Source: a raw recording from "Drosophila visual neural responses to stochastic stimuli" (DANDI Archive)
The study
The authors alter ion channel expression in single cell types of the fly's motion-detection circuit and ask how the timing of excitatory and inhibitory inputs to the direction-selective T4 and T5 cells bears on the speed tuning of motion detection. Mi4 is an inhibitory medulla input to T4.

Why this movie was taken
It is one of many two-photon recordings of Mi4, from control flies and flies with RNAi against the calcium channel cacophony in Mi4, made to compare their visual responses. This living female carries the RNAi. One panel shows GCaMP6f in Mi4 neurons of the optic lobe (brighter when calcium rises; excitation 930 nm). The session used visual stimuli, but what was shown during this clip, and when, is not stored. Clip: 0 to 59.69 s, 195 frames, each averaging 4 raw frames (about 0.31 s per frame at the stated 13 Hz; the file also says 3 Hz, taken as an error), so faster changes are blurred. Frames appear already motion-corrected; 91 strongly shifted raw frames were moved back, leaving black margins and possible jumps. Smoothing 1 px, fixed contrast, gamma 0.9, enlarged 2x; no bleaching correction. Stripes or uniform flicker are probably stray stimulus light. Scale and orientation unknown. The excerpt was not chosen for its content and may be uneventful.

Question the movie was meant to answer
Does calcium in Mi4 neurons with cacophony RNAi change during a visual-stimulus session, and if so where, when and how strongly?

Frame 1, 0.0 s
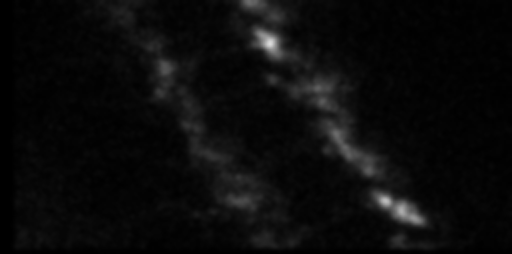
Mi4 neurons are columnar interneurons of the fly's medulla, about one for each point in visual space. Each normally sends a process through the medulla and branches in a distal set of layers and again in a proximal one, around layer 10, where it contacts T4 dendrites. In other work, Mi4 depolarises to light increments, with slow, sustained responses, and releases GABA onto one side of the T4 dendrite, helping to make T4 direction-selective. Cacophony, the voltage-gated channel that admits calcium at fly presynaptic terminals, is targeted here by RNAi, so the experiment asks how much visually driven calcium remains and how its timing changes.

In this frame, the labelled Mi4 processes form two roughly parallel bands with a dark gap between them, probably the distal and proximal arbor layers; which is which cannot be told without orientation. GCaMP6f is unevenly bright: a few compact patches along one band, probably arbors of one or several columns, stand out from dimmer neighbours, and the other band is weaker throughout. These patches could hold more calcium, but more indicator, denser branches or better focus would look the same. One frame therefore gives only a baseline, showing neither a visual response nor the knockdown's effect.

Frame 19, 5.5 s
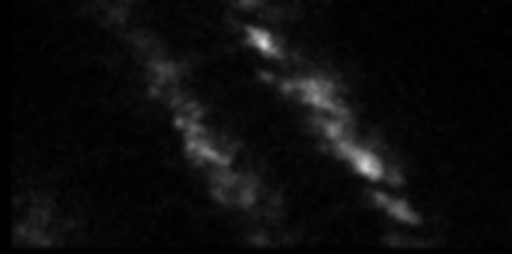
Calcium in the Mi4 arbors is probably changing column by column, so the knockdown has apparently not silenced these cells. Over the first 3.7 s GCaMP6f fades along both bands, as if calcium were relaxing from an earlier rise. At 4.6 s the two compact patches toward the ends of the brighter band flare while the arbors between them stay dim. By 5.5 s those middle arbors have brightened about threefold, the middle of the other band has risen too, and the lower-end patch has dropped below its starting level.

If the bands are two arbor layers of the same columns, their joint rise fits depolarisation of whole Mi4 cells, with remaining cacophony or other calcium channels carrying the influx. What depolarises them is unclear. A stimulus reaching neighbouring points of visual space could make columns peak in turn, but no stray display light is detectable in the dark parts of the field, unlike in other recordings of this set, so spontaneous or movement-related activity is at least as likely. The tissue also shifted just before the rise, at 5.2 s, so a focus change may contribute. Faint new signal beyond the dimmer band rises with the arbors and may be out-of-focus Mi4 branches.

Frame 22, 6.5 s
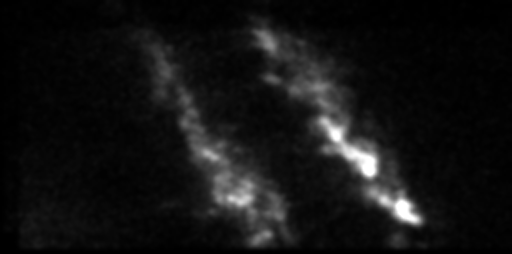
Calcium probably rises first in one group of Mi4 columns and then in their neighbours, with both bands taking part. At 5.8 s GCaMP6f flares along the upper and middle arbors of the brighter band and the matching stretch of the other band, while the lower end of each stays dim. By 6.5 s the upper arbors have faded in both bands. The lower end has lit up in both, and the lower-middle patch of the brighter band is strong again.

This matched shift strengthens the idea that the bands are two arbor layers of the same columns, as does a faint neurite entering the gap at 5.8 s. Input reaching neighbouring columns in turn could produce it, with calcium entering through residual cacophony or other channels. However, the arbors look smeared at 6.2 s, a large tissue jump begins as the lower end lights up at 6.5 s, and the faint signal beyond the dimmer band has halved, so a tilting focal plane could explain part of the shift.

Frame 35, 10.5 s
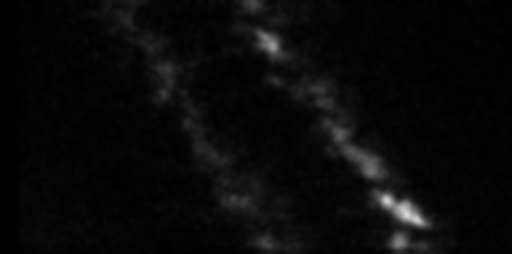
Calcium in the middle Mi4 columns probably falls back toward rest, while the columns at the two ends of the brighter band stay active for longer. The lower arbors and the other band's lower part are still at their peak at 6.8 s. GCaMP6f then drops together in the middle arbors of the brighter band and along the other band, mostly by 7.7 s, with a small rebound near 8.6 to 8.9 s. Falling in both bands fits whole cells repolarising, so that calcium channels close while pumps and exchangers, known from other neurons, clear the remaining calcium. The tissue stood displaced until 7.4 s and then moved back, so refocusing could have added to the fall.

The end arbors behave differently. The upper-end arbor doubles from 6.5 s to a plateau at 8.0 to 8.9 s, and the lower-end arbors hold close to twice their starting brightness until about 10 s before easing. These levels exceed those at the start, so indicator amount or branch density alone cannot explain them; prolonged depolarisation with continuing calcium influx is more likely, as Mi4 is known for sustained responses. The knockdown's effect on decay cannot be judged without controls.

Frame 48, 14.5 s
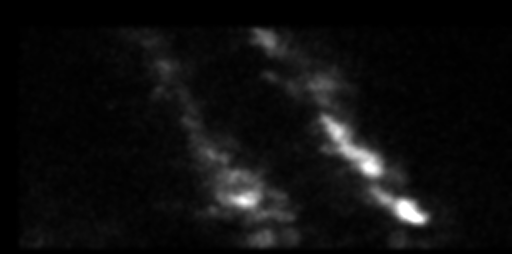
Calcium in one group of Mi4 columns probably surges again after about three seconds of quiet, so these cells still seem able to produce repeated large rises under the knockdown. Until about 13.2 s GCaMP6f stays low or sinks further in the middle arbors, while the end arbors dim and fluctuate. They nevertheless remain the brightest, which may reflect more indicator or denser branching there. At 13.8 s the upper and middle arbors brighten modestly in both bands. From 14.2 s, and more strongly by 14.5 s, the lower half of the brighter band and the lower part of the other flare, while the upper-end patch fades.

This upper-then-lower order resembles the one around 6 s, and the matched rise in both bands again suggests whole columns depolarising. However, a tissue jump sets in as the flare starts at 14.2 s and is complete at 14.5 s, when extra branches appear beside the dimmer band, so a focus change probably contributes. Both lower-column flares so far have come with such a jump. With no display light detectable, activity linked to the fly's own movement is as plausible as visual drive.

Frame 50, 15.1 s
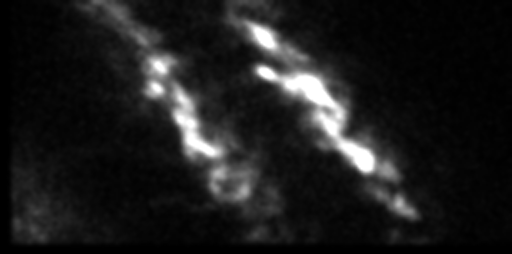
Calcium in the upper and middle Mi4 columns probably rises steeply as the lowest columns fall, giving the broadest surge so far. At 14.8 s the lower flare has already dropped and GCaMP6f is modestly brighter along the upper parts of both bands. By 15.1 s the upper and middle arbors of both are intensely bright, and the lowest arbors are dim. Much of the brighter band is saturated, so its peak cannot be measured.

The arbors that flare, including a short spur into the gap, were already faintly visible in the same arrangement at 14.5 s, favouring a real calcium rise over new branches entering focus. The handover could reflect visual contrast moving or switching between neighbouring points, with residual cacophony or other channels carrying the influx. It now runs from lower to upper columns, so the earlier upper-then-lower order was not a consistent sweep. The tissue also moved back over this interval, and a tilting focal plane could exaggerate the switch.

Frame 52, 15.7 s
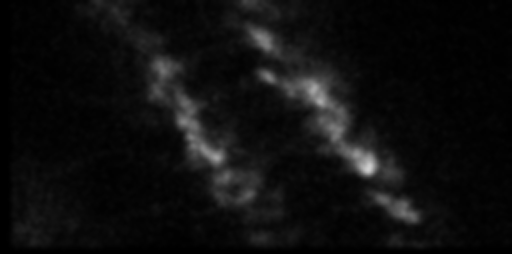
Calcium in the upper and middle Mi4 columns is probably falling almost as abruptly as it rose, making the surge a brief transient rather than a sustained response. GCaMP6f drops steeply in both bands by 15.4 s and further by 15.7 s, to less than half its peak, while the lowest arbors of the brighter band change little. The same branches and spur dim in place, so repolarising cells, closing calcium channels and calcium clearance are a reasonable explanation, within GCaMP6f's usual off-rate. Saturation at 15.1 s hides the true size and rate of the fall.

At 15.4 s faint neurites cross the gap, one running from the spur to the other band, the best evidence so far that the bands are two arbor layers of the same columns. The haze beyond the dimmer band fades in step with these arbors, whereas the dark tissue on the opposite side hardly changes. It is therefore more likely out-of-focus Mi4 signal than stray light, though small movements may still add to the drop. Decay this fast cannot be credited to the knockdown without controls.

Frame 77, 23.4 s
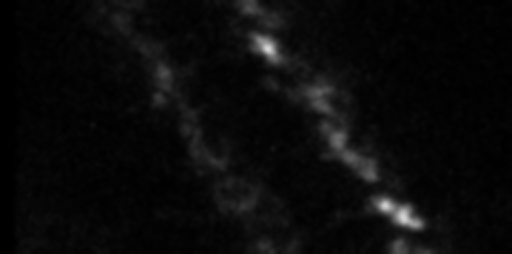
Calcium in most Mi4 columns probably finishes returning to a low baseline, then rises again in the columns at the two ends of the brighter band. By 16.9 s GCaMP6f has fallen further in the middle arbors of both bands, while the lower-end arbors brighten briefly. A large tissue jump at 17.2 s brings no flare in either band, so displacement alone does not light these arbors up. All of them are dim from 18.2 to 20.9 s, about as expected if pumps and exchangers have cleared the surge. The lower-end arbors climb from about 21.5 s and peak at 22.5 s; by 23.4 s they have eased but remain bright, the upper-end arbors are stronger, and the middle ones have recovered modestly.

The end arbors' large swings mean that indicator amount or branch density alone cannot explain their brightness. This time the other band barely brightens, so the rise may be confined to one arbor layer or a few columns, though the lowest columns' partner arbors may lie outside the field. The middle arbors look smeared at 22.2 s, so movement or focus may contribute; visual drive and the knockdown's effect remain untested.

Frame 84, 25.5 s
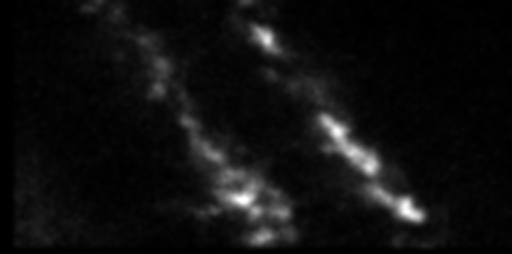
Calcium probably surges in a lower group of Mi4 columns after a separate rise in the uppermost ones has ended. The upper-end arbor brightens by about half to a peak at 24.3 s, with a modest rise in the middle arbors at 24.0 s, and then fades; the other band's lower arbor is still a faint ring of branches at 24.0 s. One edge of the ring brightens at 24.6 s and strongly by 24.9 s, as the lower-middle arbors of the brighter band begin to rise. Both climb further by 25.2 s, and the lower-end arbors are brighter at 25.5 s, while the upper-middle arbors of the brighter band fade.

The rise starts in branches already visible, and its first step at 24.6 s precedes the tissue jump that sets in around 24.9 s and peaks at 25.2 s, so this is better evidence for real calcium influx than the earlier movement-locked flares. The apparent lead of one band could reflect local input, different columns or unequal focus. Extra branches beside the ring appear with the jump and may be a focal change. What drives these columns remains unknown.

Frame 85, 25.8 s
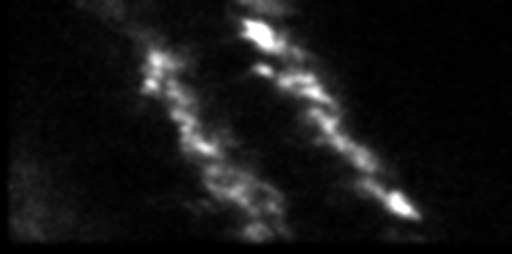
Calcium probably rises abruptly in the upper and upper-middle Mi4 columns as it falls in the lower-middle ones, so activity passes between groups of columns within about 0.3 s. GCaMP6f brightens strongly in the upper-end arbor, the spur and the upper-middle arbors of the brighter band, and along the upper half of the other band. The lower-middle arbors and the ring's bright edge fade, while the lower-end arbor stays bright.

The lower-then-upper order repeats the handover at 14.5 to 15.1 s, about 11 s earlier, and again recruits both bands and the spur, with remaining calcium channels opening as cells depolarise. Both times the handover follows a tissue jump by one or two frames, so the repeat could reflect a movement-linked input as well as a visual one; two occurrences establish neither. The haze beyond the dimmer band nearly doubles while the dark tissue on the other side stays level, which fits out-of-focus Mi4 signal rather than stray light. A tilting focal plane may still exaggerate the change, especially where the upper-middle arbors were barely visible before.

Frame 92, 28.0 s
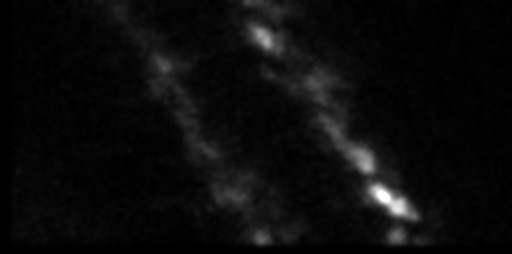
Calcium in the middle Mi4 columns probably peaks and then drains over about 1.5 s, leaving the lower-end arbors most active. At 26.2 s GCaMP6f saturates along the upper-middle and lower-middle arbors of the brighter band as the lower end dims. The lower-middle patch stays saturated at 26.5 s while the upper-middle arbors have already fallen. Both bands then fade to near baseline by 28.0 s, and the lower end recovers from 27.4 s. Because the lower-middle arbors rebrightened, the handover at 25.8 s was not a clean transfer.

Faint neurites again cross the gap until 27.4 s, supporting whole columns repolarising and then clearing calcium. The upper-end arbor dims later, mainly by 28.0 s, which could mean prolonged depolarisation, though saturation hides when its decline began. Tissue shifts at 26.5 to 27.4 s and fading distant haze may exaggerate the fall. Large transients evidently persist in this fly, but how strongly the knockdown reduces them cannot be judged.

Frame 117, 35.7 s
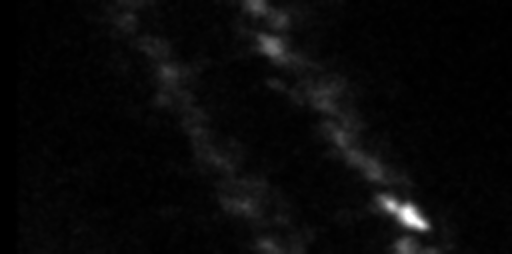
Calcium in most Mi4 columns probably settles to a low baseline for about six seconds, then rises sharply in the lowest columns. By 29.2 s GCaMP6f has fallen in the middle arbors of both bands, and the lower-end arbors sink more slowly until 34.5 s. From 34.8 s they climb again, and by 35.7 s they reach saturation, while the upper-end and middle arbors and the other band brighten only slightly.

Within the lower end, the outermost patch is now brightest, whereas the inner patch was brightest at 28.0 s. The two may belong to separate columns, or to differently active branches of one cell. So local a rise, in branches visible throughout, is hard to explain by focus alone, although the tissue shifts slightly.

Lower columns also flared before the broad surges near 15 and 26 s, but they rise at other times as well, and no display light is detectable here. Their recurrence therefore does not identify a cycling stimulus; spontaneous or movement-related input is as likely. Whether other columns follow is not yet visible.

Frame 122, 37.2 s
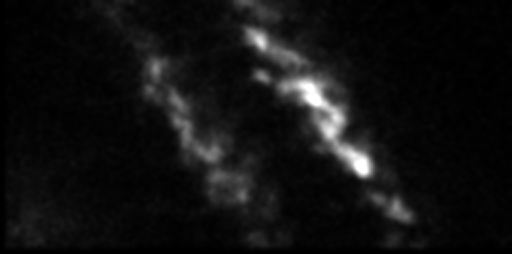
Calcium probably spreads from the lowest Mi4 columns to the middle ones, answering the question left at 35.7 s: the other columns do follow. The lower-end arbors stay near saturation until 36.3 s, then fall steeply by 36.9 s. Meanwhile GCaMP6f rises modestly in the upper-end and upper-middle arbors from 36.3 s, and the lower-middle patch flares at 36.9 s. By 37.2 s the middle arbors of the brighter band are close to or at saturation, and the spur and much of the other band, including the ring, have brightened too.

This is the third such lower-to-middle handover, about 11 s after the surges near 15 and 26 s, though the surge near 6 s came only about 9 s before the next. Such loose spacing, without detectable display light, does not separate a visual stimulus from a slow internal or movement-linked rhythm; residual cacophony or other channels could carry the influx in either case. Here the middle columns surge without a large jump, which favours real calcium entry, although smearing at 36.9 s could alter the apparent order. The faint haze at 37.2 s lies only beyond the dimmer band, so it is probably out-of-focus Mi4 signal.

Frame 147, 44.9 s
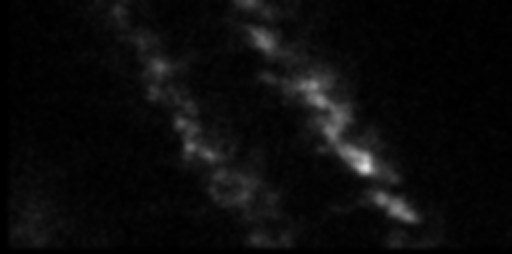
Calcium in the upper Mi4 columns probably peaks just after the middle ones, and activity then passes to the lowest columns, which stay active for about seven seconds. At 37.5 s the upper-end arbor, the spur and the upper half of the other band reach their peak as the upper-middle arbors fade. The lower-end arbors rebrighten from 37.5 s and are near saturation at 37.8 s; the ring starts to rise then, before the tissue jump of 38.5 s, and fades within about 1.5 s.

The lower-end arbors dip by about a third near 40.3 s, climb to a second maximum around 43 s, and drop by half between 44.3 and 44.6 s. This far outlasts GCaMP6f's off-rate, so it suggests continuing calcium influx, perhaps through residual cacophony or other channels during maintained or repeated depolarisation. Sustained responses are known for Mi4, but input to these columns could simply last longer. The lower-middle arbors also stay above rest throughout.

At 44.9 s the middle arbors rise modestly in both bands. The lower end had already fallen one frame earlier, so the two changes are not a simple simultaneous exchange, and a small tissue shift may contribute.

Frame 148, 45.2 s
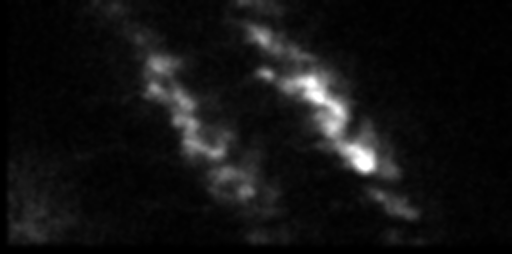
Calcium in the middle Mi4 columns probably climbs steeply, turning the modest rise at 44.9 s into a fifth broad surge, while the lowest columns keep falling. Within about 0.3 s GCaMP6f reaches or nears saturation in the upper-middle and lower-middle arbors of the brighter band. It also brightens in the spur, along the middle of the other band and on one edge of the ring, but the upper-end arbor changes less. The arbors brighten where they were already visible and before any large jump, which makes refocusing a weaker explanation than it seemed at 44.9 s.

The joint rise again fits whole columns depolarising, with calcium entering through residual cacophony or other channels. It comes only about 8 s after the previous surge, so the input does not follow a strict cycle. The haze beyond the dimmer band doubles along with the arbors while the opposite side stays dark, as in earlier surges, which fits out-of-focus Mi4 signal rather than stray stimulus light.

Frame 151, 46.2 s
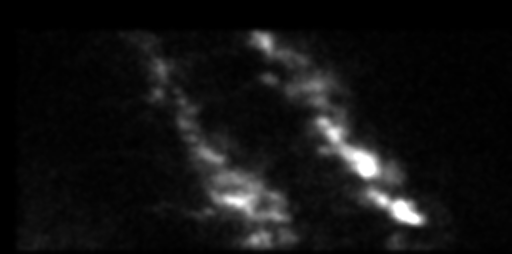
Calcium in the lower Mi4 columns probably surges as the upper-middle ones drain, so the activity shifts back down within a second. At 45.5 s GCaMP6f falls in the upper- and lower-middle arbors of the brighter band and in the lower part of the other, while the spur and upper-end arbor still rise a little. By 46.2 s the lower-end and lower-middle arbors are saturated, and the ring and the branches below it are bright, but the upper-middle arbors and spur have faded.

The lower-middle patch dips and then saturates again, as it did around 26 s, so these columns may receive two closely spaced inputs, with renewed influx through remaining calcium channels. The lower-end arbors barely brighten before the large tissue jump that begins at 45.8 s; most of their rise comes with it, as do extra branches around the ring, so refocusing probably enlarges it. Movement of the fly could equally accompany a real change in Mi4 activity, and these frames cannot separate the two.

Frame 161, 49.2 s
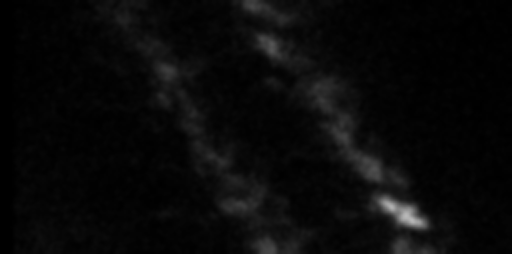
Calcium in the lower-middle Mi4 columns probably collapses within about 0.6 s and then drains more slowly, while the columns at both ends of the brighter band hold theirs. By 46.8 s GCaMP6f has dropped steeply in the lower-middle arbors and the ring, and both keep fading until 49.2 s. The upper-end arbor stays raised until 47.4 s. The lower-end arbors dip only briefly, return to saturation around 47.7 to 48.3 s and ease clearly by 49.2 s.

The fast fall begins while the tissue is still displaced and the extra branches around the ring remain visible in place, which favours cells repolarising and clearing calcium over loss of focus; the tissue slides back by 47.4 s, so later fading is less certain. As after the surge near 37 s, the lowest columns outlast the middle ones, although for a shorter time here. Longer-lasting input, continued influx through remaining calcium channels or slower clearance could explain that. The difference between columns of one knockdown fly cannot show what losing cacophony does.

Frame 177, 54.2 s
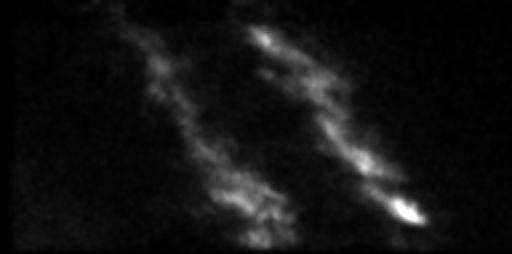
Calcium probably stays low in the middle Mi4 columns for nearly three seconds, then rises first in the upper-end arbor and next in the lower columns. Until 51.7 s the middle arbors and ring are dim while the lower-end arbors keep a moderate signal. GCaMP6f climbs in the upper-end arbor from 52.3 to 53.5 s, with the spur and upper-middle arbors slightly brighter from 52.9 s. At 53.5 s the lower-middle arbors, the ring and the outer lower-end patch take off, and they peak at 53.8 s as the upper-end arbor dims. By 54.2 s the lower-middle arbors have already eased, the outer lower-end patch is still saturated, and the upper-middle arbors and other band are starting to rise.

The upper-end lead in a compact, already visible arbor suggests local calcium influx before whole columns join. The lower rise comes with a large tissue jump from 53.5 to 54.2 s, when extra branches appear beside the ring, as at 14.5 and 46.2 s; movement that accompanies activity could exaggerate it. No display light is detectable, and neither visual drive nor a knockdown effect is established.

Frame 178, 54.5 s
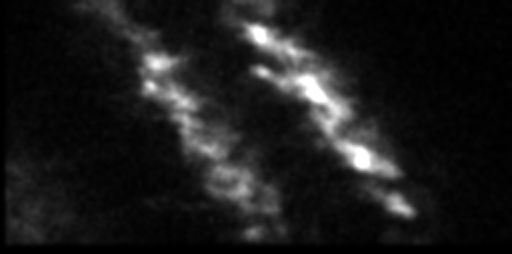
Calcium probably surges through the upper and middle Mi4 columns while falling in the lowest ones, completing the broad rise that is under way. Within about 0.3 s GCaMP6f saturates in the upper-end, upper-middle and lower-middle arbors of the brighter band, and the spur and the upper and middle parts of the other band brighten sharply. The outer lower-end patch drops from saturation, and the branches below the ring fade.

This resembles the lower-to-upper handovers near 15 and 26 s, each of which also followed a tissue jump by one or two frames. The rise in both bands again fits whole cells depolarising, with influx through residual cacophony or other channels. The recurring sequence suggests an input shared by many columns, which could be tied to the fly's movement; no display light is detectable to support a visual one. The spur and upper-end arbor were already visible, which supports real calcium rises, and the haze beyond the dimmer band grows with them as out-of-focus Mi4 signal would. However, the tissue moves back and the branches look crisper, so refocusing probably exaggerates the exchange.

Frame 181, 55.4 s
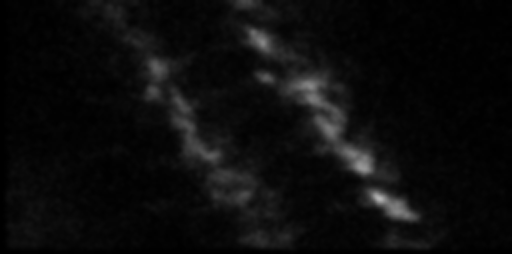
Calcium probably peaks in the middle Mi4 columns and then drains across both bands within about 0.6 s, before the lowest columns begin to recover. At 54.8 s GCaMP6f strengthens in the middle arbors of the other band, the spur and the lower-middle patch, which is broadly saturated. Both bands then drop steeply by 55.1 s and further by 55.4 s, while the inner lower-end patch brightens at 55.4 s, as it did after earlier surges.

The same spur, ring and branch pattern dims in place, so repolarisation, closing calcium channels and calcium clearance explain the fall better than loss of focus. A faint neurite joins the spur to the other band at 54.8 and 55.1 s, again supporting two arbor layers of the same columns. The haze beyond the dimmer band fades in step with the arbors while the opposite side hardly changes, so it is probably out-of-focus Mi4 signal and not stray light. Saturation hides the true peak, and the fall's speed cannot be credited to the knockdown without controls.

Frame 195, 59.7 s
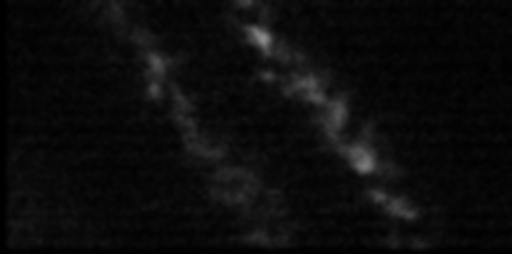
Calcium in the middle Mi4 columns rises a second time just as display light probably comes on, giving the clip its one likely visual response. Fine horizontal stripes and a roughly doubled background appear across the whole field at 56.0 s and persist to the end; no such light was detectable before. In that same frame GCaMP6f starts to climb in the spur, the middle arbors and the upper half of the other band, peaking at 56.3 s, about 1.5 s after the main peak. The spur rises about sixfold, far more than the added light, with no large tissue jump, and a faint neurite again leaves it into the gap. Whole columns depolarising to a light increment, as Mi4 does in other work (PMC8891015), fits well, with residual cacophony or other channels carrying the influx.

The upper-end arbor and ring take little part, and the lower-end arbors fall to their lowest level. The middle arbors then lose more than half their peak by 59.7 s while the light persists, perhaps through adaptation or changing contrast. A single onset, soon after a surge that had no visible light, could be coincidence. Earlier transients therefore need another explanation, such as spontaneous or movement-linked input, or a display too dim to detect; cacophony's contribution remains unknown.

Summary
Mi4 neurons are columnar medulla interneurons; in other work they depolarise to light increments (PMC8891015) and release GABA onto T4 dendrites (PMC5435463). Here their processes form two bands, probably the distal and proximal arbor layers of the same columns, because both usually brighten together and faint neurites cross the gap during surges. Calcium rose in recurring, column-dependent transients, separated by low periods such as 18 to 21 s and 29 to 34 s. Broad surges peaked near 5.8, 15.1, 26.2, 37.2 to 37.5, 45.2 and 54.5 to 54.8 s. A smaller rise at 56.3 s began in the frame in which display light first became detectable. Most middle-column surges fell steeply within about a second, as expected if cells repolarise, calcium channels close and calcium is cleared. The end columns behaved differently: the lowest rose before or after the middle ones and stayed bright from about 37.8 to 44.3 s, with a partial dip near 40.3 s. By 59.7 s most arbors were dim again. Remaining cacophony or other calcium channels probably carried the influx.

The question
The movie answers it partly. Calcium in these Mi4 neurons very probably changes, repeatedly and strongly: arbors already visible in dim frames (0.0, 28.0 s) become saturated at 15.1 s and again near 26, 37, 45 and 54.5 s. The lower columns have separate rises, clearest at 35.7 s. Saturation hides true peaks, 0.3 s averaging blurs onsets, and tissue jumps at 6.5 to 7.4, 14.2 to 14.5, 24.9 to 25.5, 38.5 to 39.4, 45.8 to 47.1 and 53.5 to 54.2 s make the accompanying lower-column rises less certain. Only the 56.0 to 56.3 s rise coincides with stimulus light, whose stripes cover the field from 56.0 s; it is therefore the best candidate for a visual response. The earlier surges, 8 to 11 s apart, came with no detectable light and are more likely spontaneous or movement-linked, although a dim or steady display cannot be excluded. In one control clip, a 30 s stretch without stimulus light shows slow drift rather than brief field-wide surges. That is one fly in a different field, so whether the knockdown weakened, slowed, spared or even promoted activity remains open.

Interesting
First, the lowest arbors dim whenever the middle columns surge (near 5.8, 15.1, 26.2, 37.2, 45.2, 54.5 and 56.6 s), often within 0.3 s. This could mean inhibition between columns, different inputs, or a tilting focal plane. Confidence in the exchange is moderate; it occurs at 56.3 to 56.6 s without a large jump. Mapping receptive fields, then stimulating single points during volumetric imaging, would separate these.

Second, the middle columns rose as stimulus light appeared, while the upper-end and lowest columns did not, and they faded while the light persisted. This suggests a local light-increment response that adapts or follows changing contrast; confidence is moderate, since there is one onset. Repeated flashes with recorded timing, in control and knockdown flies, would test it.

Third, every broad surge before the light came within about 1.5 s of a large tissue jump, and the lower columns peaked with the jump. Refocusing alone is unlikely: the ring began to brighten before the jumps near 25 and 38.5 s, and a jump at 17.2 s brought no flare. Behaviour might drive or modulate Mi4; confidence in the coupling is fairly high, in its cause low. Co-expressing a calcium-insensitive red fluorophore while tracking the fly in darkness and with stimuli would distinguish these.

